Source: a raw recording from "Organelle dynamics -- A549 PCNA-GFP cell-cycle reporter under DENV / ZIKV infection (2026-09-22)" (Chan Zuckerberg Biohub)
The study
Live A549 human lung adenocarcinoma cells, endogenously tagged with PCNA-GFP, were left uninfected or infected with Dengue or Zika virus at MOI 5 and filmed in 3D on the mantis label-free and light-sheet microscope. Seeding was 70,000 cells per well. The collection has 28 fields per condition, one well each, for following the cell-cycle reporter and cell morphology with and without infection.

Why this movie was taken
It is one field of the uninfected control, well C2. Left panel: PCNA fluorescence (white), a reporter of DNA replication foci in S phase. Right panel: label-free phase of the same field, one plane. There are 91 frames, 30 min apart, from 3 h to 48 h after the other wells were infected; 0.227 µm per pixel. Fluorescence is a projection that may not span the cells' whole depth, reduced in size, with gamma 0.55 and fixed contrast; the brightest parts can saturate. Bleaching, drift and focus are uncorrected. Fields of one well can overlap, so they are not independent replicates. The field was not chosen for what it shows and may be uneventful.

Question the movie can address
How do the PCNA signal and the form, position and number of cells behave over time without virus?

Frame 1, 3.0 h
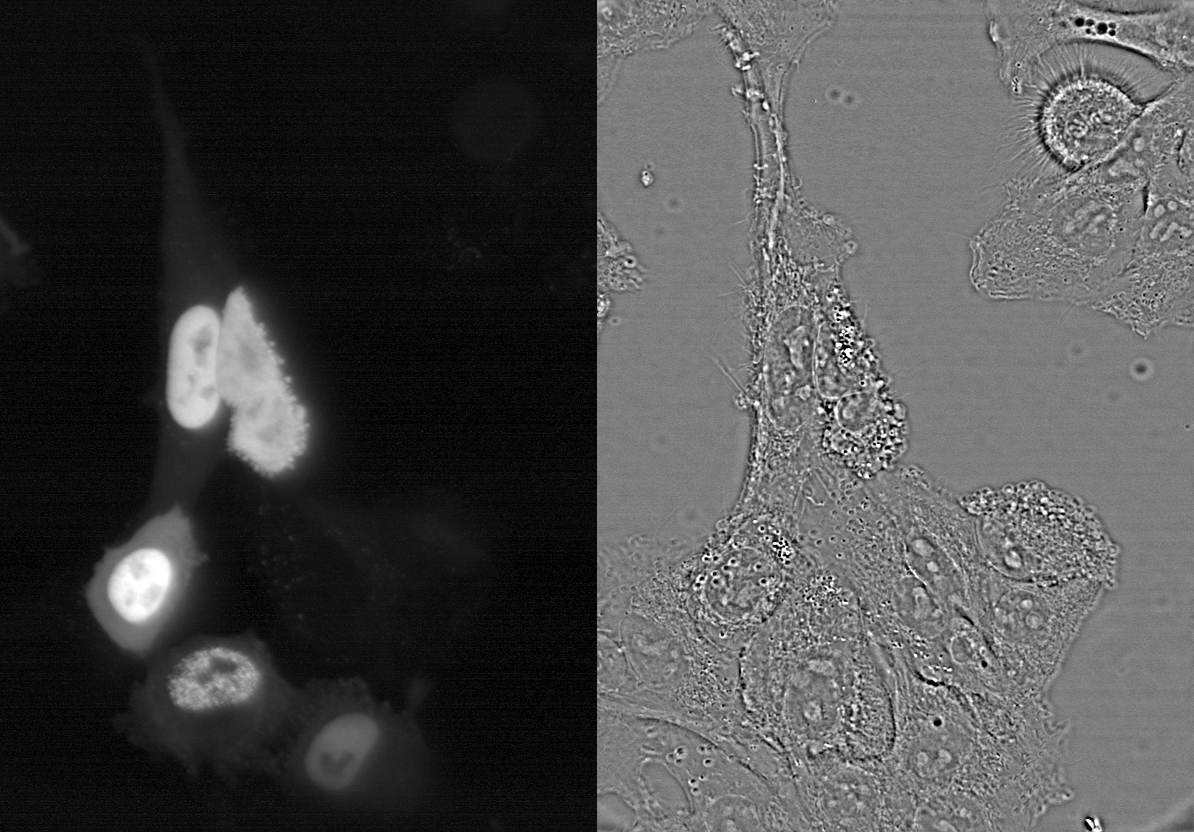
These are A549 lung adenocarcinoma cells, growing as loose, spread epithelial islands with open substrate between them. PCNA is the sliding clamp that holds DNA polymerases on the template. It is diffuse in the nucleus in G1 and G2, gathers into foci at replication sites in S phase, and spreads through the cell when the nuclear envelope breaks down in mitosis. Without virus, this field shows how that cycle, and cell shape, movement and number, run by themselves.

The population is cycling and out of step. One nucleus is packed with PCNA foci around dark nucleoli, so its cell is in S phase. The elongated cell, the brightest one and a dim one have smooth nuclear PCNA with nucleolar gaps, which fits G1 or G2; a single frame cannot separate these. Beside the elongated cell, two small, knobbly cells lie together with PCNA throughout their bodies and little nuclear enrichment. They are probably new daughters still re-importing PCNA, though the division was not seen and stress could also roughen their surface. In the neighbouring island, a rounded cell held by radiating retraction fibres is probably in mitosis.

Many cells visible in phase have almost no PCNA signal, probably because tagging or expression varies, so the reporter follows only a subset.

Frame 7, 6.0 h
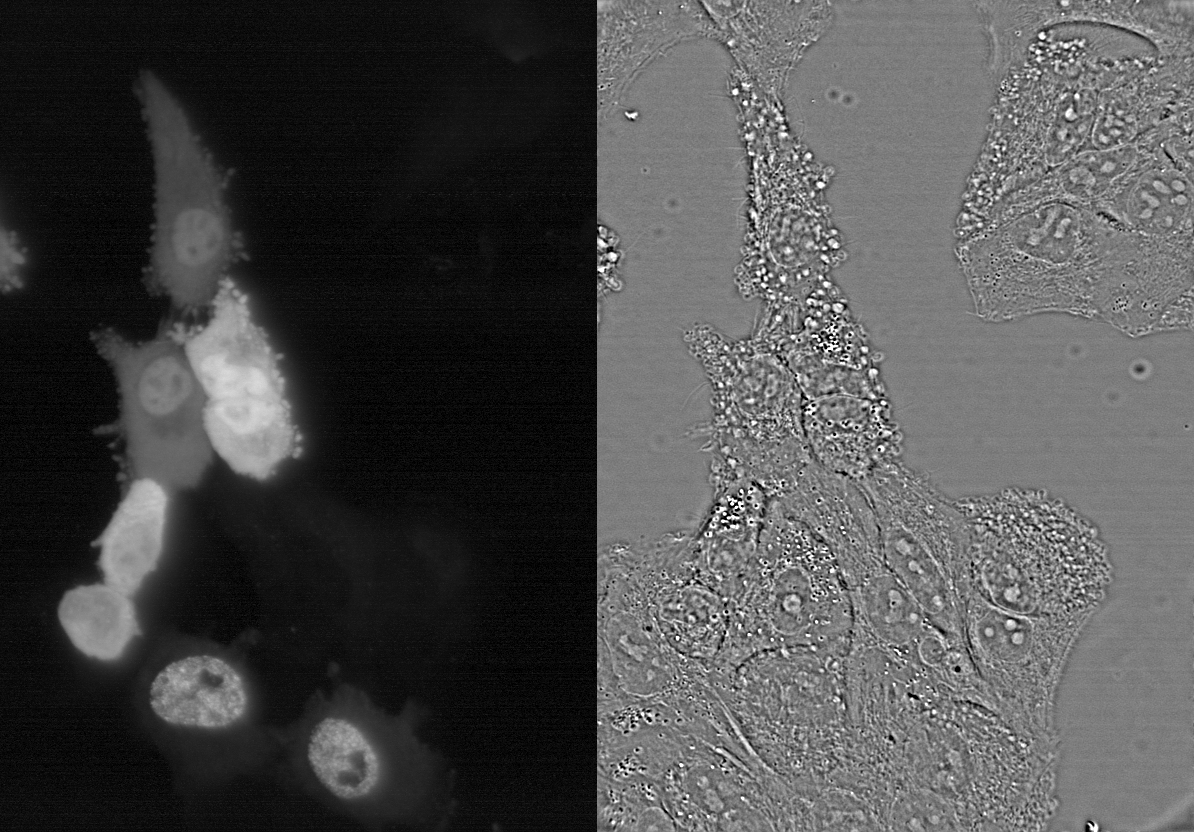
The interval settles who was in G2. The elongated cell and the brightest one both divided, while the dim one entered S phase.

At 4.0 h the bright cell's nucleus was compact and indented, probably prophase. By 4.5 h its PCNA had spread through the cell around two darker bands, probably separating chromosomes, and two daughters followed at 5.0 h. The elongated cell rounded up between 4.0 and 4.5 h, its nuclear PCNA diluting into the whole body. By 5.0 h its daughters were spreading back along the mother's former axis, probably guided by retraction fibres such as the thread left above it. Their nuclei regained modest PCNA enrichment by 5.5–6.0 h.

The dim nucleus was smooth until 4.0 h and then filled with foci, so it had been in G1. Its neighbour is still replicating.

These newborn cells have knobbly surfaces, which supports reading the earlier pair as daughters, and that pair's nuclei are slowly becoming distinct. The rounded cell in the neighbouring island has flattened, as expected after mitosis.

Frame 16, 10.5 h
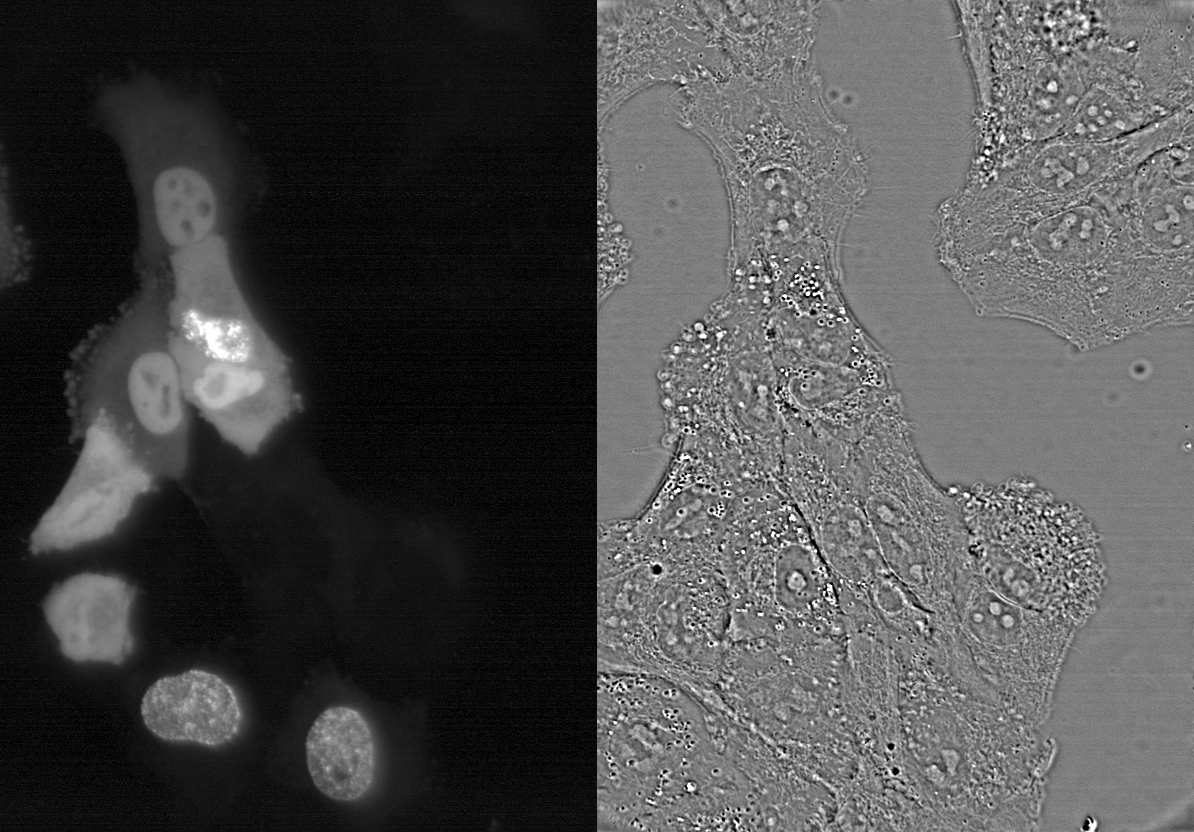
The first daughters here to change phase belong to the early knobbly pair. Between 9.0 and 10.0 h one of their nuclei switched from smooth PCNA to intense clustered foci, while its sister stayed smooth. That fits abrupt loading of PCNA clamps onto DNA at S-phase entry. The clusters are coarser than in the two replicating cells below and the nucleus is misshapen, so replication stress or DNA damage remains possible.

The elongated cell's daughters look like G1 cells. They flatten, mostly losing their knobbly surface, while their nuclei enlarge and PCNA contrast with the cytoplasm rises, probably through continued import. The brightest cell's daughters, born about the same time, have separated and flattened too but show little nuclear enrichment, so recovery after mitosis differs between lineages.

The two replicating nuclei keep their foci. In one, the nucleolar gap fills in and foci gather at the rim by 10.0–10.5 h, suggesting progress toward mid or late S, when peripheral heterochromatin replicates in other cells.

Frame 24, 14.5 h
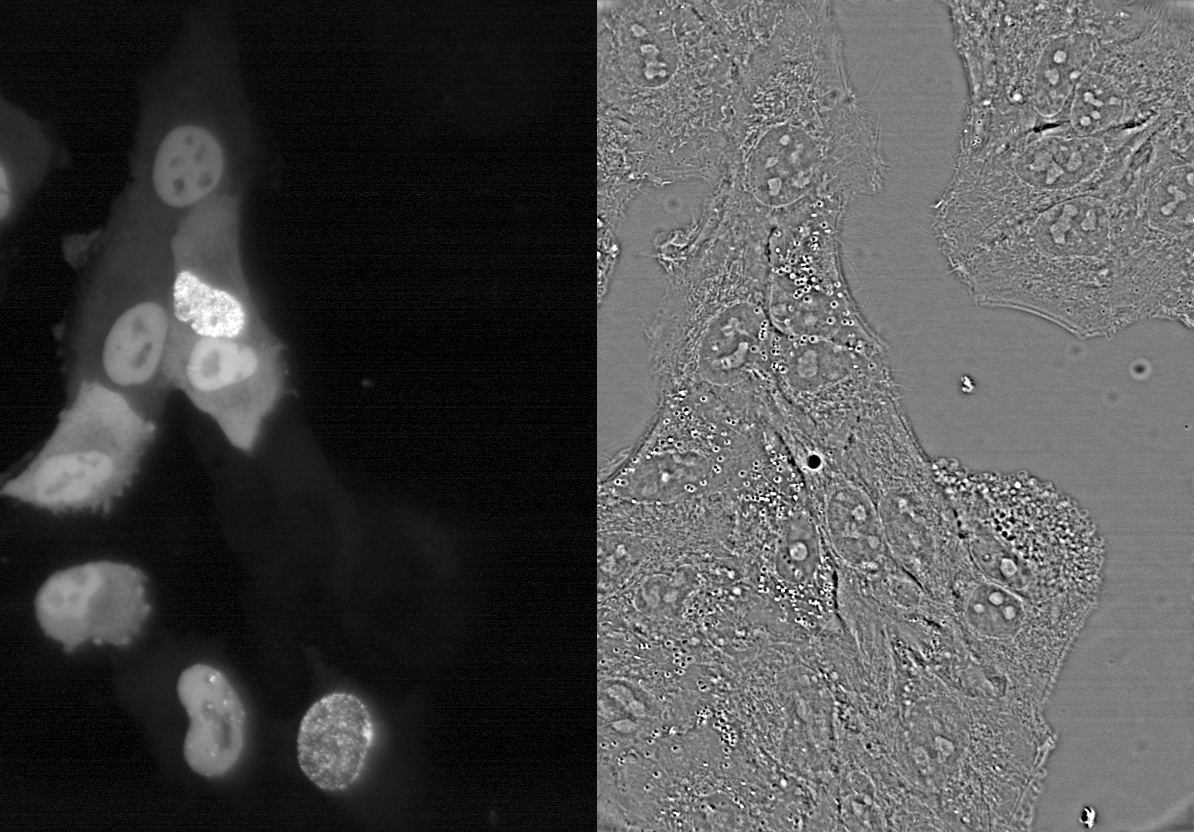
One nucleus of the lower replicating pair finishes S phase. Its PCNA foci coarsen into separate bright clusters by 14.0 h, the pattern of late-replicating heterochromatin in other cells. By 14.5 h the signal is almost smooth, with only a few spots left, so most clamps have been unloaded within half an hour and the cell is entering G2. This supports the earlier reading of progress toward late S. Its neighbour is still full of fine foci, with a brighter patch at the rim.

In the early knobbly pair, the replicating daughter's clusters spread into dense granules filling a smoother nucleus. That favours ordinary S phase over the replication stress or damage raised earlier, though saturation hides detail. Its sister remains smooth, so the pair is at least 4.5 h out of step.

The elongated cell's daughters stay smooth, consistent with G1. The brightest cell's daughters only now show modest nuclear enrichment around nucleolar gaps, so import is slow but not absent. At the upper islands, cells spread over much of the open substrate.

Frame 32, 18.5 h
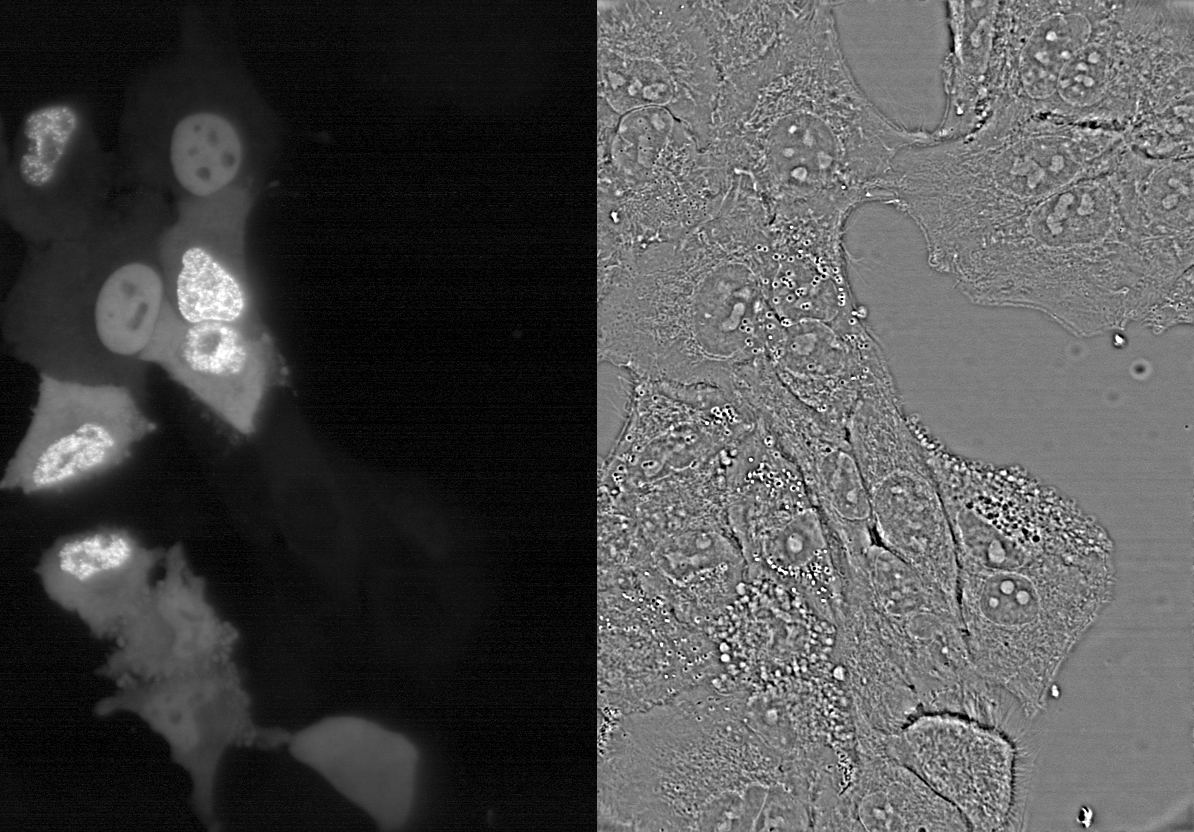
The two lower cells move from replication into mitosis, after a G2 of about 2 h. The one that had just cleared its foci is smooth at 15.0–16.0 h and a sphere at 16.5 h, its PCNA dispersed through the cell. By 17.0 h it has two knobbly daughters, which then spread with little nuclear PCNA. Its neighbour follows: coarse foci dwindle to scattered spots at 16.5 h, vanish by 17.0 h, and by 18.5 h PCNA fills a contracting body, so the nuclear envelope has probably just broken down. Each took about 2 h from last spots to mitosis, close to the 2.2 h measured with a PCNA reporter in HeLa cells [PMC3447815].

Other cells commit to replication. The brightest cell's daughters gain foci by 16.0 and 16.5 h, about 11 h after birth and nearly together despite slow import. The early pair's lagging sister follows by 18.0 h, some 8 h after its twin, which is still replicating. A dim, lobed nucleus that moved in beside the upper cells was smooth at 18.0 h and has loaded foci by 18.5 h. The elongated cell's daughters remain smooth, probably in G1.

Spreading cells now bridge the upper islands.

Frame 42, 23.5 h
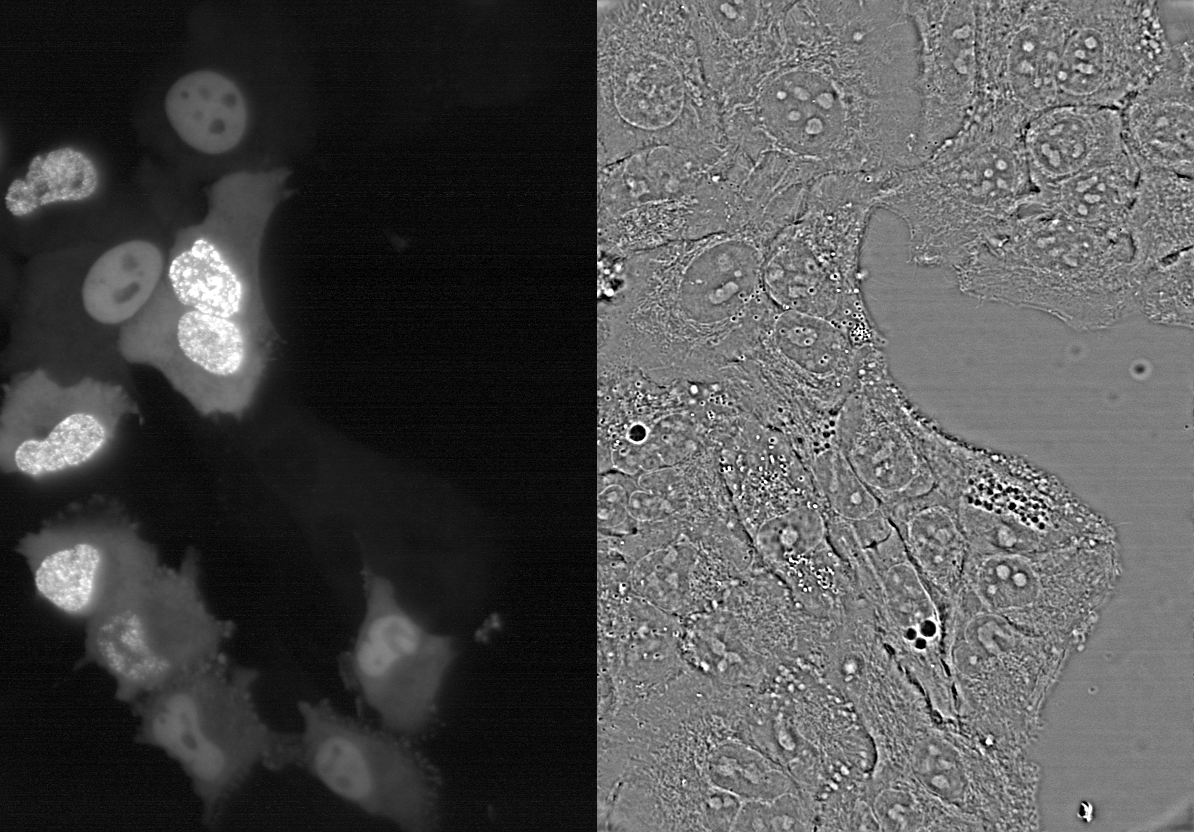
The cell caught as its envelope broke down completes division. At 19.0 h it is a contracted, knobbly body, and by 19.5 h a cleft separates two daughters, which show nuclear PCNA again by 21.0–22.0 h. That enrichment strengthens by 23.5 h, as expected if they are re-importing the clamp.

Of the two daughters born at 17.0 h, one loads PCNA into fine foci by 23.0 h, while its sister stays smooth. Its G1 lasted only about 6 h, against about 11 h for the brightest cell's daughters, so even sisters time this decision separately.

In the early pair, the lagging sister's foci now fill more of its nucleus. Its twin is still replicating some 13.5 h after entry, against about 7 h for a whole S phase in HeLa cells [PMC3447815], so slow replication is again possible. The two large smooth nuclei show no foci, consistent with extended G1.

Cells the reporter barely marks also divide: one near the centre is a sphere at 19.5 h and two faint lobes at 20.0 h. Others round up in the upper island, where cells have nearly closed the small gap.

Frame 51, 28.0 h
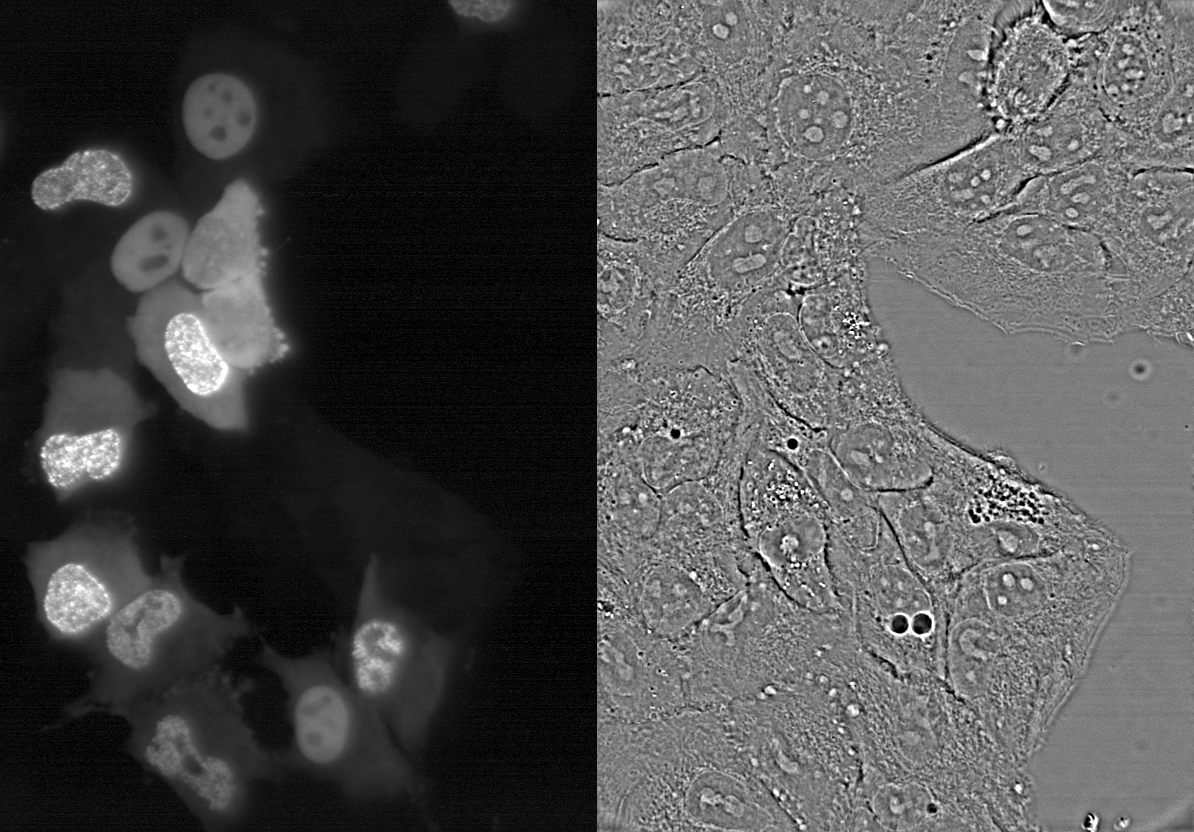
The early pair's leading twin finally completes S phase and divides. At 25.0 h only large PCNA clusters remain on an otherwise smooth nucleus. These clear by 25.5 h, and by 26.0 h the nucleus is compact and indented, probably in late G2 or prophase. By 26.5 h the cell is a sphere with PCNA dispersed around a darker band, probably the metaphase plate, and two knobbly daughters appear by 27.0 h. Its S phase therefore lasted about 15.5 h, yet it reached mitosis about 1.5 h after its last spots. Slow replication remains plausible, but this argues against damage severe enough to hold it in G2. Its lagging sister is still full of foci.

The lower families enter replication one cell at a time. The 17.0 h-born sister that had stayed smooth gains foci by about 26.5 h, some 3.5 h after its twin. One daughter of the later division follows by 27.5 h, while its sibling stays smooth. The elongated cell's daughters remain without foci, about 23 h after birth, consistent with prolonged G1 or quiescence.

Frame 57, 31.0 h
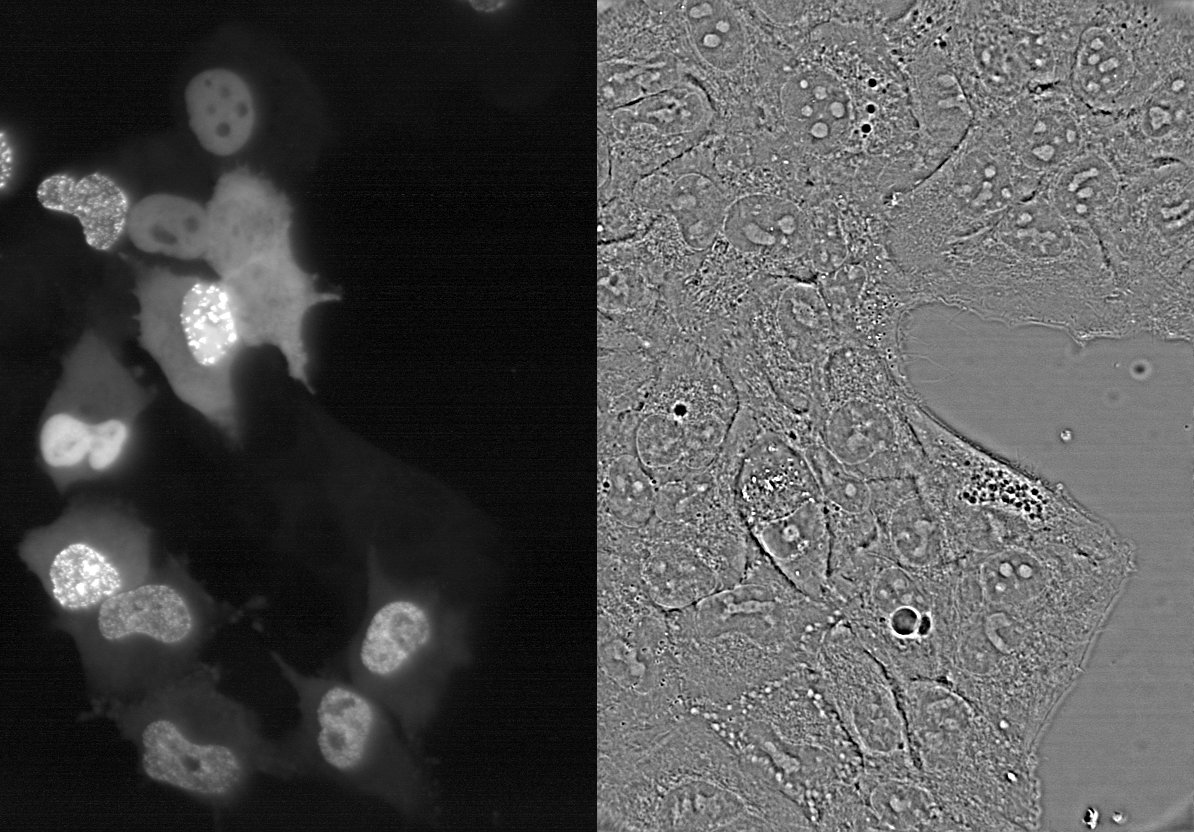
A second replicating lineage finishes S phase, almost certainly one of the brightest cell's daughters. Its dense foci condense into separate bright clusters by 29.5 h. Most are gone by 30.0 h, leaving a few spots at the rim of a smooth, two-lobed nucleus, and by 30.5 h these have cleared too. The last clamps were therefore unloaded within about an hour, and the cell is now in G2 after roughly 14 h of S phase. Its sister remains full of foci.

The early pair's lagging sister is close behind: by 31.0 h its foci stand as distinct clusters on a smoother background, as expected in late S. With three such long S phases, slow replication looks more like a common trait here than one damaged nucleus.

The last smooth cell of the lower families gains foci by 29.0 h, so all four daughters are replicating.

The twin's daughters lose their knobs and spread, yet their nuclei barely stand out 4 h after birth, suggesting slow re-import. The elongated cell's daughters remain smooth. In the upper sheet, cells advance into the open notch.

